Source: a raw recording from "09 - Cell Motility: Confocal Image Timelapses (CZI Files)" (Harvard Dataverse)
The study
Live cells with a constitutive red fluorescent reporter were imaged hourly in hydrogels (3D culture inferred) to track motility. There are three conditions, Control, Stiff and CondMed (inferred: untreated, gel stiffening, conditioned medium), each with three gels and three fields per gel, in four sessions. Species, cell type and gel composition are not stated.

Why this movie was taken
It is one recording of many, not chosen for what it shows: Control, gel 2, field 2, first session. Left (grey): red reporter, maximum projection of 27 confocal planes (nominal step 5.67 µm), 10x/0.30. Right: the same signal in red over brightfield (middle plane only), which the authors used to track gel drift. Each panel is the same 639 µm field, 1.07 µm/pixel. 11 frames, 1 h apart, labelled hours 2-12; what hour 0 marks is unknown. Depth is lost in the projection. Drift is uncorrected, so motion shared by the whole field is gel or stage drift, and cells can brighten or fade by changing depth. Contrast is fixed within the movie (gamma 0.65); the brightest parts saturate. Brightfield also shows objects outside the imaged depth, so lack of red does not mean lack of reporter. Any large round outlines are unidentified.

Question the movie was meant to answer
Do the cells in a control hydrogel move or change shape over these hours, and if so how, once whole-field drift is set aside?

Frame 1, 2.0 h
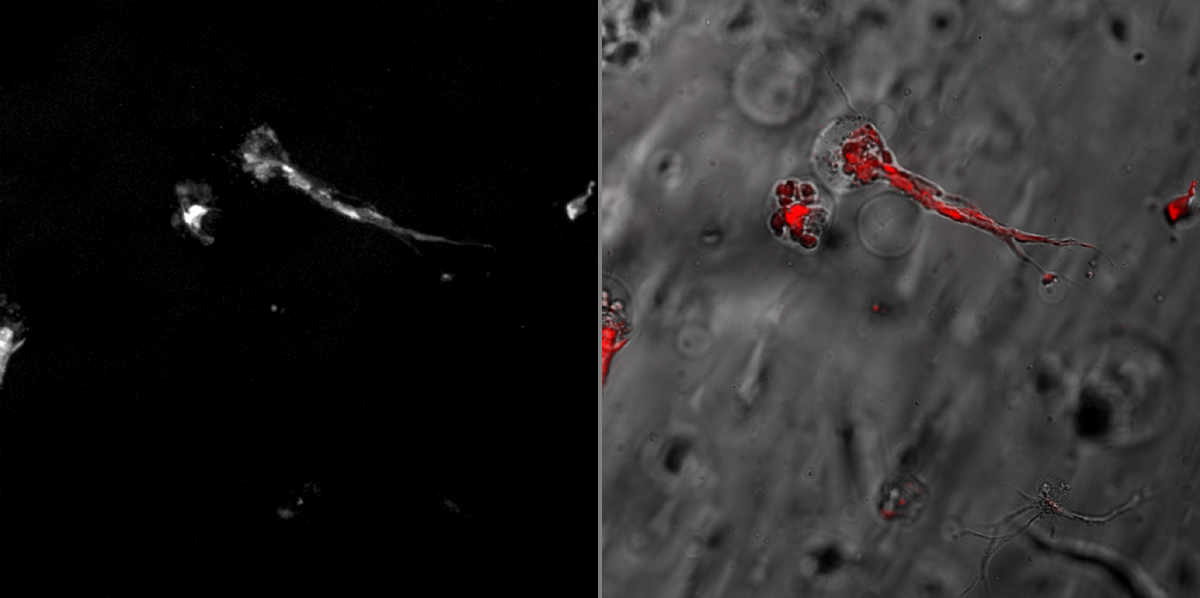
Cells embedded in a hydrogel, probably in 3D, can move only by gripping the matrix and making or finding a path through it. In other 3D cultures, actin polymerisation extends a process, integrins anchor it where ligands exist, myosin contraction pulls the body along, and proteases may loosen the mesh. Weakly adhesive or confined cells can instead push out pressure-driven blebs. This control series tests which of these, if any, occurs without stiffening or conditioned medium. The constitutive reporter marks cell bodies and processes, but does not report actin, adhesion or signalling.

At this first time point, the cells are in very different states. One cell, or possibly several closely aligned, is strongly polarised: a lobed, granular end lies against a rounded outline, and a process tapers to a fine forked tip, spanning nearly 300 µm. Its neighbour is compact, with bulbous lobes around a bright core; these could be blebs of a living cell or early fragmentation in a dying one. A cell at the field edge also combines lobes with a pointed extension. Farther away, a branched cell spreads thin arms with little reporter signal, and a granular, dim body may be debris or a dying cell. The shapes imply earlier spreading, but neither travel nor its direction can be read yet.

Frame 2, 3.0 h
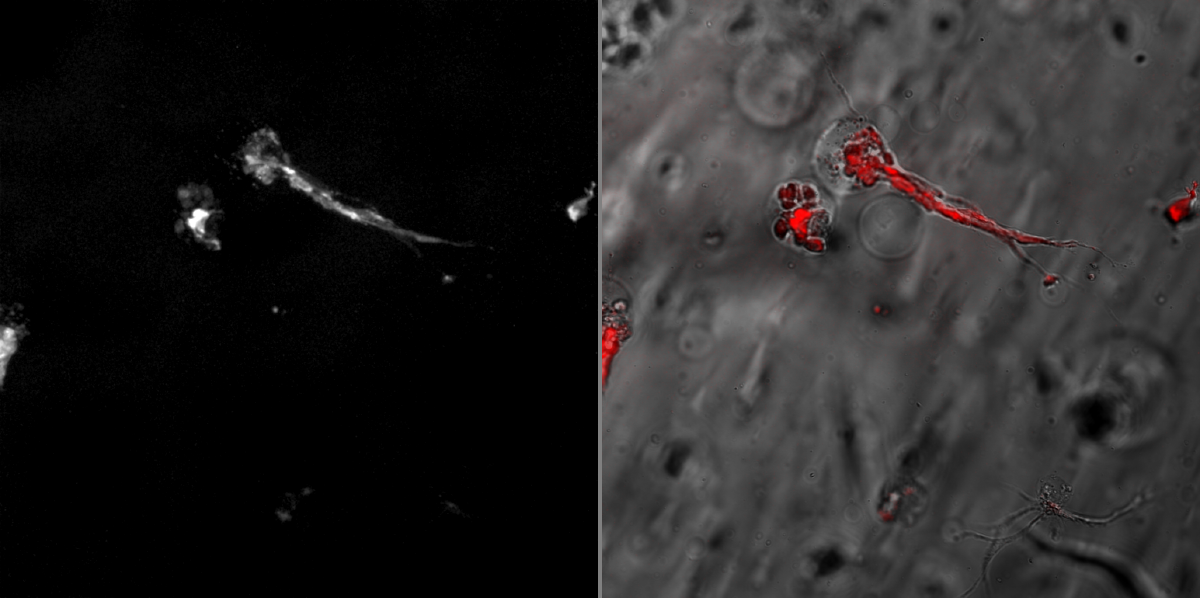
The cells remodel locally this hour without clear migration. The long polarised cell keeps its granular end and shaft in place relative to neighbouring features, which all share a drift of about 2 µm. Its far tip is the changing part: the thinnest reporter filling draws back by roughly 20 µm, while the fine thread beyond it, already there in brightfield, keeps its course and its curved end. The cell is probably withdrawing cytoplasm from a process whose membrane stays attached to the gel, so this end is retracting more than probing.

The compact neighbour's bright core shifts about 4 µm beyond the drift, toward a lower arm that also brightens, but its dim lobes move only about 1 µm. Cytoplasm has been redistributed inside the cell; the whole cell has not travelled. Lobes lasting an hour fit poorly with single bleb cycles, which in other cells last about a minute. Stable blebs, known from confined cells (PMC6158345), repeated blebbing and slow fragmentation all remain possible.

The cell at the field edge nearest it loses a side spike, probably by retraction, while its body stays put. At the opposite edge, another cell adds a small knob to its short process. The branched cell holds its arms.

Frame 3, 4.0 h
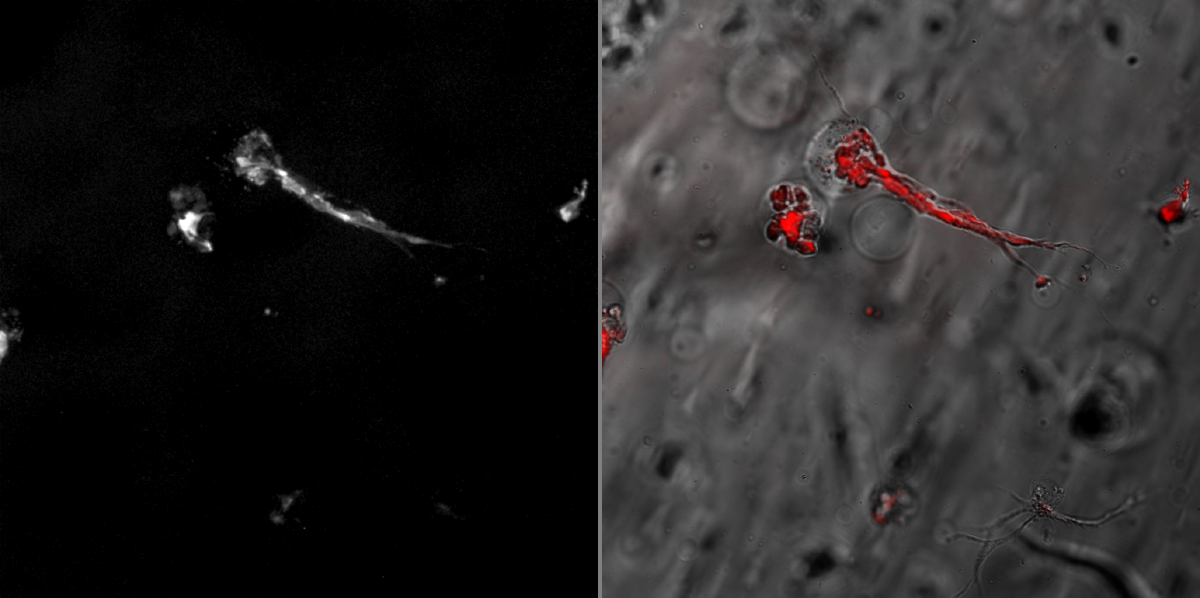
The cells mostly hold their ground this hour: the whole field shifts by about 9 µm, and the cells, outlines and small debris travel with it. The long cell keeps its granular end and shaft fixed relative to those references, so it is not pulling its body forward. Its reporter-filled tip instead slips back again, by about 6 µm, while the thread ahead keeps the same bends and the same curved end. A process that empties without its thread swinging or recoiling is probably still held along its length by the gel.

The compact neighbour's core moves only about 1 µm beyond the drift, so last hour's shift toward the arm has not become migration. Its upper and side lobes keep much the same arrangement while reporter concentrates at the end of the lower arm. This favours long-lived lobes over rapidly cycling blebs, but does not show whether the cell is viable.

The branched cell again holds its arms. Drift carries much of one edge cell out of view and the other further in. The cell brought further in also changes: its knobbed process advances about 4 µm and its side knob grows, an early sign of protrusion without movement of the body.

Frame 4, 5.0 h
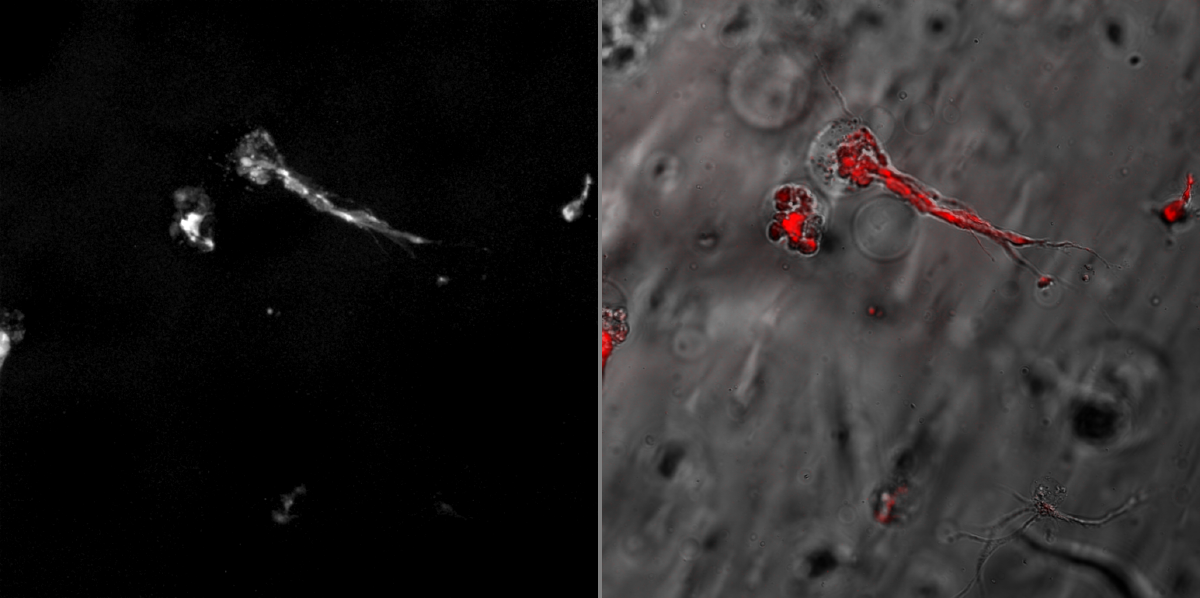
The cells again change their ends and edges without moving their bodies, and the long cell shows two opposite activities. At its far tip the reporter-filled end retreats another 3-6 µm and gathers into a brighter, blunter bulge, while the thread ahead and the lower fork branch stay as they were. Cytoplasm is probably being drawn back along this branch, leaving a process too thin to show much reporter. Farther back, the shaft puts out a hair-thin side filament about 40 µm long that was absent an hour ago. Its speed and thinness suggest a filopodium-like, actin-based probe, although a fibre pulled out by contact would look similar. The granular end and shaft follow only the roughly 2-3 µm field drift.

At the field edge nearest this tip, another cell's process loses its side knob, becomes smoother and advances about 5 µm while its body stays put. The cell has probably settled on one protrusion over two.

The compact neighbour keeps its place and its arm changes by only about 2 µm, but one of its upper lobes broadens and becomes more knobbly. These lobes are therefore not wholly inert. The branched cell holds its arms.

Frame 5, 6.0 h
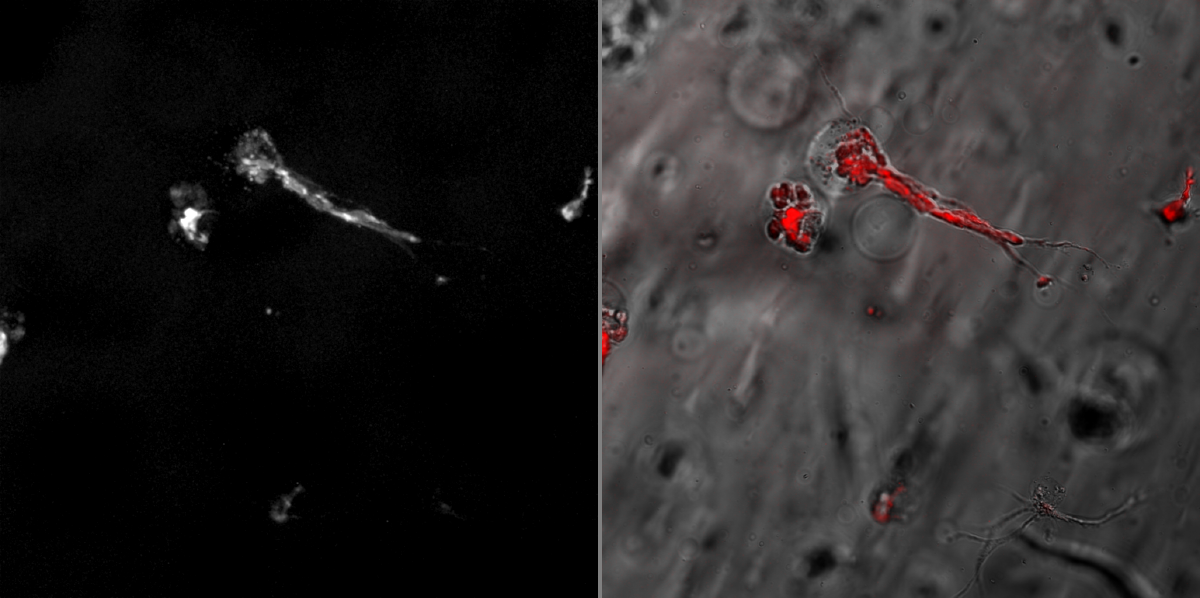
The cells keep reshaping in place, and this hour the compact neighbour changes most. Its bright lower arm shortens and shifts by roughly 10 µm toward the core, beyond a field drift of about 1 µm, and the core recoils about 3 µm with it. A thin, curved process on the core's other flank becomes clearer, and the upper lobe that had broadened regains its earlier form. The cell is probably redistributing cytoplasm by local contraction, without enough traction to translocate. Reversible changes in both arm and lobe weaken the idea of simple, progressive fragmentation, but do not exclude slow dying.

The long cell holds its granular end and shaft. At its far tip, the reporter-filled end rounds into a blunt bulge and withdraws about 5-8 µm toward the shaft, while the thread ahead persists unchanged in brightfield. Last hour's fine side filament has gone, so that probe lasted no more than about two hours and won no visible foothold.

The cell at the field edge nearest this tip keeps its body in place but extends its process by a further 7-8 µm, roughly in line with its earlier growth. This is directed elongation, not the back-and-forth of the compact cell. The branched cell holds its arms.

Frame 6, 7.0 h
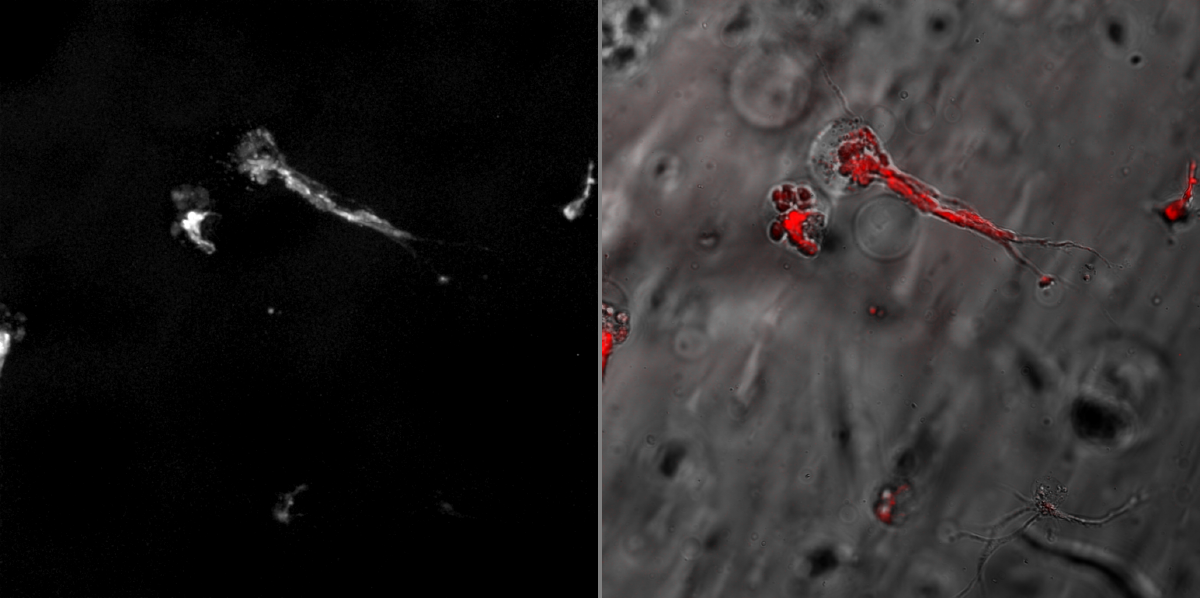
The long cell makes its largest withdrawal so far this hour. Its reporter-filled end drops back about 13 µm, and the bright bulge that had formed there moves roughly 20 µm toward the shaft and dims, as if its cytoplasm were being returned to the main body. The granular end and shaft do not move, and the thread left ahead keeps its shape. The process is therefore emptying, not pulling; contraction behind the bulge is a likely cause, but the reporter cannot show it.

The compact neighbour partly reverses last hour's contraction: its lower arm pushes back out by about 6-8 µm beyond a field drift of about 2 µm and becomes a more continuous, tapered process, and the core follows by about 3 µm. The thin curved process persists and lengthens slightly. Retraction followed by re-extension of the same arm is probably a living cell's cytoskeleton working against weak or short-lived anchorage, although cytoplasmic flow could also refill the arm. The dimmer upper lobes hold their arrangement.

At the opposite edge, another cell's process advances a further 5 µm while its body stays put. At the left edge, more of the neighbouring cell's tapering body is visible, as the drift alone would produce. The branched cell holds its arms.

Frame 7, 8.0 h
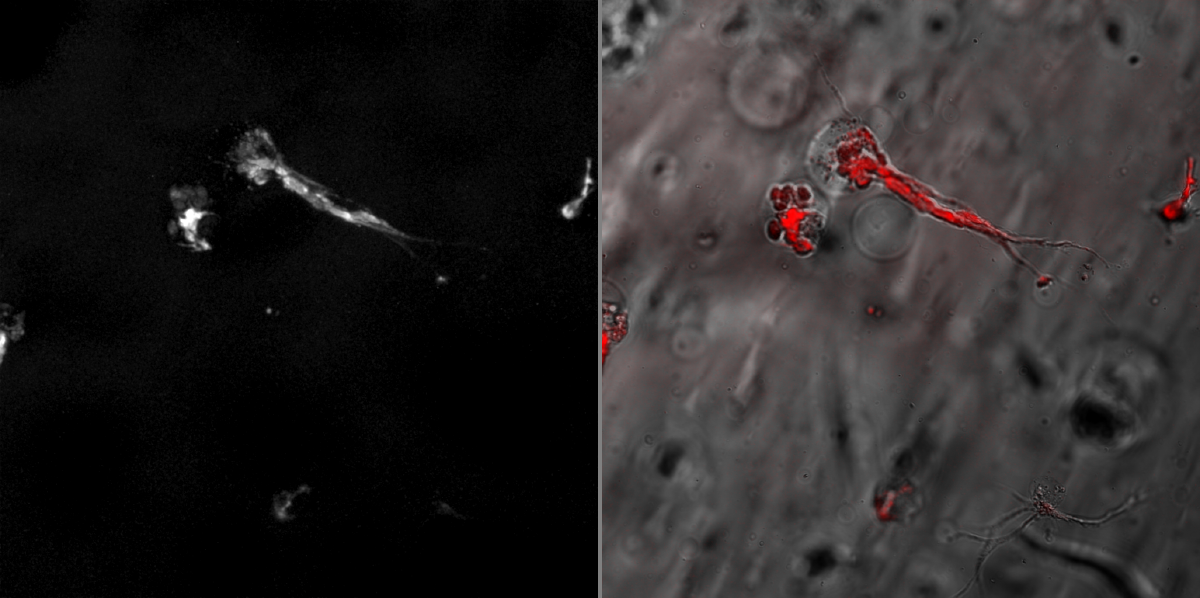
The compact neighbour is still rebuilding its lower arm without going anywhere. Last hour's tapered arm now ends in a broader foot, with its tip pulled back about 3 µm beyond the roughly 2 µm field drift and a thin spur extending sideways, back beneath the cell. The cell has probably split its protrusive effort between two directions, which cannot produce steady travel. Its core slips back by less than 2 µm, the thin curved process stays out and the dim upper lobes keep their arrangement, so remodelling remains confined to one part of the cell.

The long cell's withdrawal comes to a pause. The bulge has merged into the shaft, which now tapers smoothly toward the fork, and the filled end holds nearly the same place as last hour. The thread ahead persists with only faint reporter. Cytoplasm has left this process without the body moving, so the thread is a remnant of the reach, not a working leading edge.

At the opposite edge, another cell's process lengthens by about 4 µm and a thin side branch appears near its base, while its body stays put. The left-edge cell moves partly back out of view with the drift. The branched cell holds its arms.

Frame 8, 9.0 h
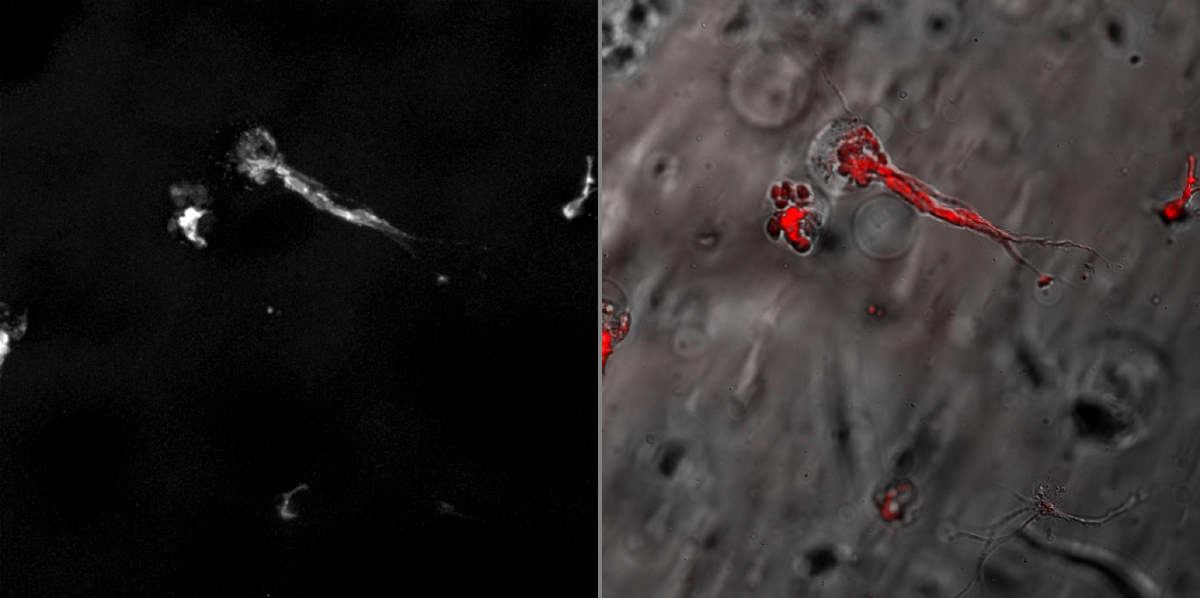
The compact neighbour now gathers itself in, withdrawing the protrusions it was holding out in different directions. The spur beneath it fades almost completely, the thin curved process shortens by about 5 µm, and the split foot of the lower arm becomes a thicker, blunt end, all against a field drift of only about 1 µm. The cell is probably contracting its cortex and drawing cytoplasm back from extensions that found no lasting grip. The core and dim lobes nearly hold their places, so last hour's two-way effort has ended without a step.

At the left edge, the bright body reaches about 3-5 µm farther into view, slightly more than drift, and its dim upper part becomes more pointed, suggesting modest extension. At the opposite edge, the advancing process gains only about 2 µm, so its growth is slowing.

The dim body far below changes abruptly: in brightfield it draws into a more compact, lobed form, and a broader strand of reporter it already had narrows into a slender hook. Such rapid remodelling makes inert debris less likely, though it does not show that the cell is healthy.

The long cell and the branched cell hold their places and shapes.

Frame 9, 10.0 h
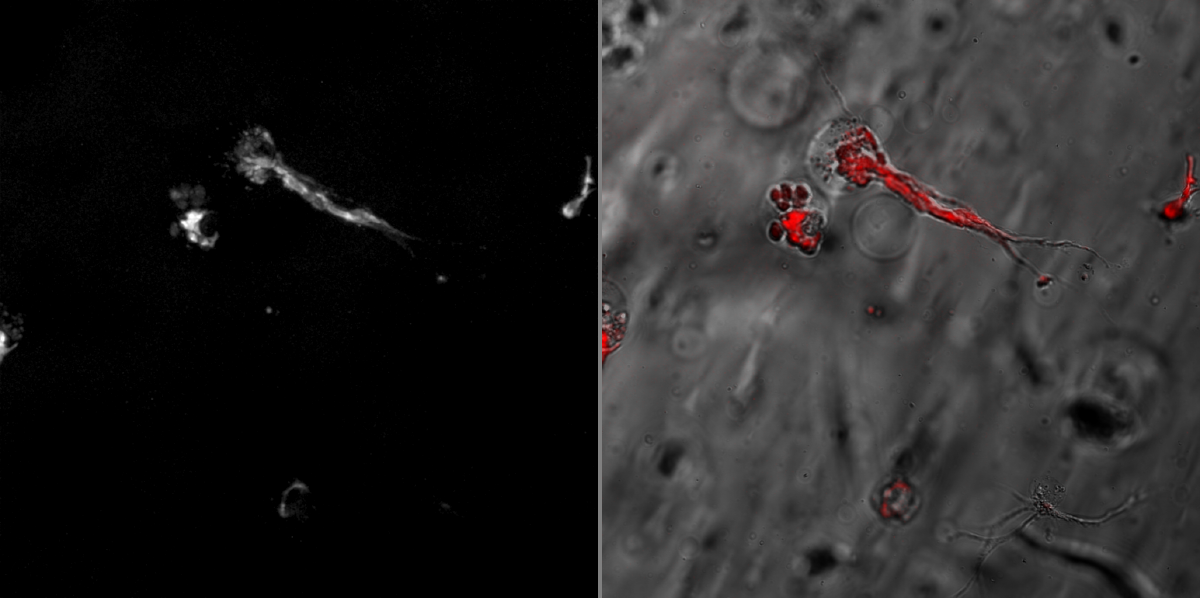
The compact neighbour reverses its withdrawal and sends its lower arm out again in a new direction. The arm now curls sideways and upward around a rounded region with little reporter, reaching about 12-15 µm beyond its blunt end at 9 h, while field drift is only about 1 µm. Actin growth and cytoplasmic flow are probably refilling it along that curved surface, which could be a reporter-poor lobe, a vacuole or an outside object. The bright core leans about 4 µm toward the arm, but the dim lobes stay put, so the cell has again turned its arm without taking a step.

The dim body far below swells back into a rounder outline in brightfield. Its hooked strand thickens and bows along the edge as a partial rim, so it has more likely been spread around the body's margin than released. Recovery of a rounded shape, swelling and dying could look similar.

At the left edge, the cell puts out a side spike of about 10 µm, while its upper part breaks into granular lobes, perhaps blebs or fragments. At the opposite edge, the other cell's process keeps its length but gains no more.

The long and branched cells hold their places.

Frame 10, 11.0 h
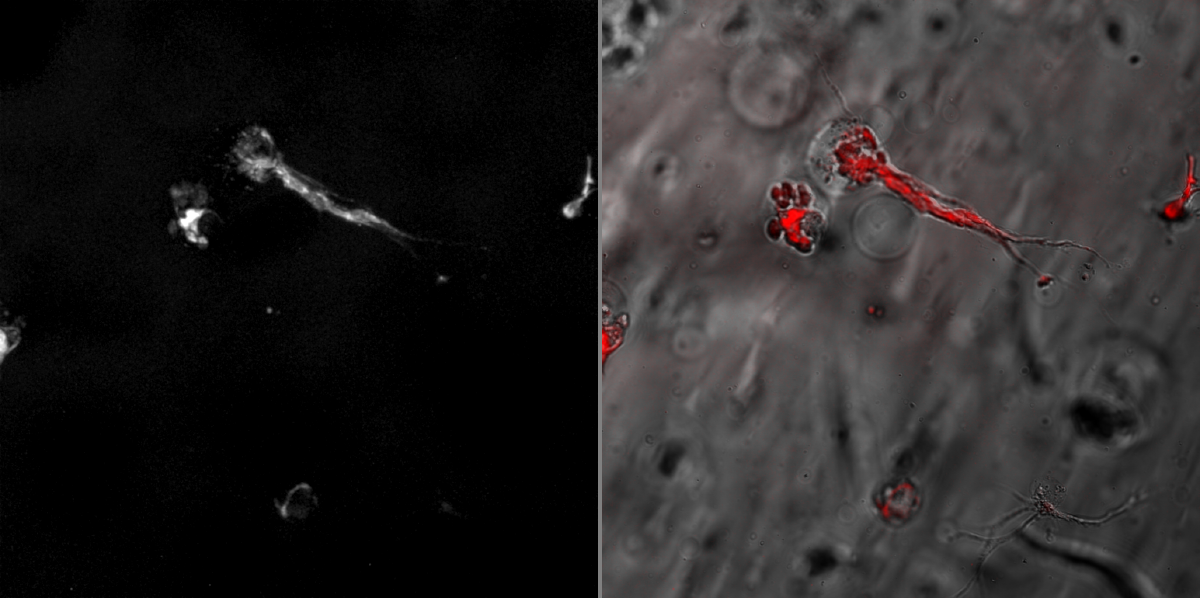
The compact neighbour swaps one protrusion for another around the same rounded region, again without a step. Its lower arm loses the upturned end and shortens by about 10 µm to a blunt tip, while the thin process at the top of the core, drawn in over the last two hours, reaches out again by roughly 10-15 µm around the opposite side; field drift is under 1 µm. A fine spike also stands out on the core's other flank, toward the dim lobes. The cell probably contracts one arm as actin growth or cytoplasmic flow lengthens others, and its core settles back about 3 µm as the arm shortens. A brighter background this hour may exaggerate faint processes, but cannot explain the lost arm end.

At the left edge, the cell keeps its side spike, which lengthens and curves up to form one side of a looped rim, and its granular lobes become fewer. Reabsorbed blebs would fit better than fragments, although lobes could have changed depth.

The dim body below puts out a short side process and its rim looks more complete, making simple dying less likely.

The long cell's body, the branched cell's arms and the extended process at the opposite edge hold their places.

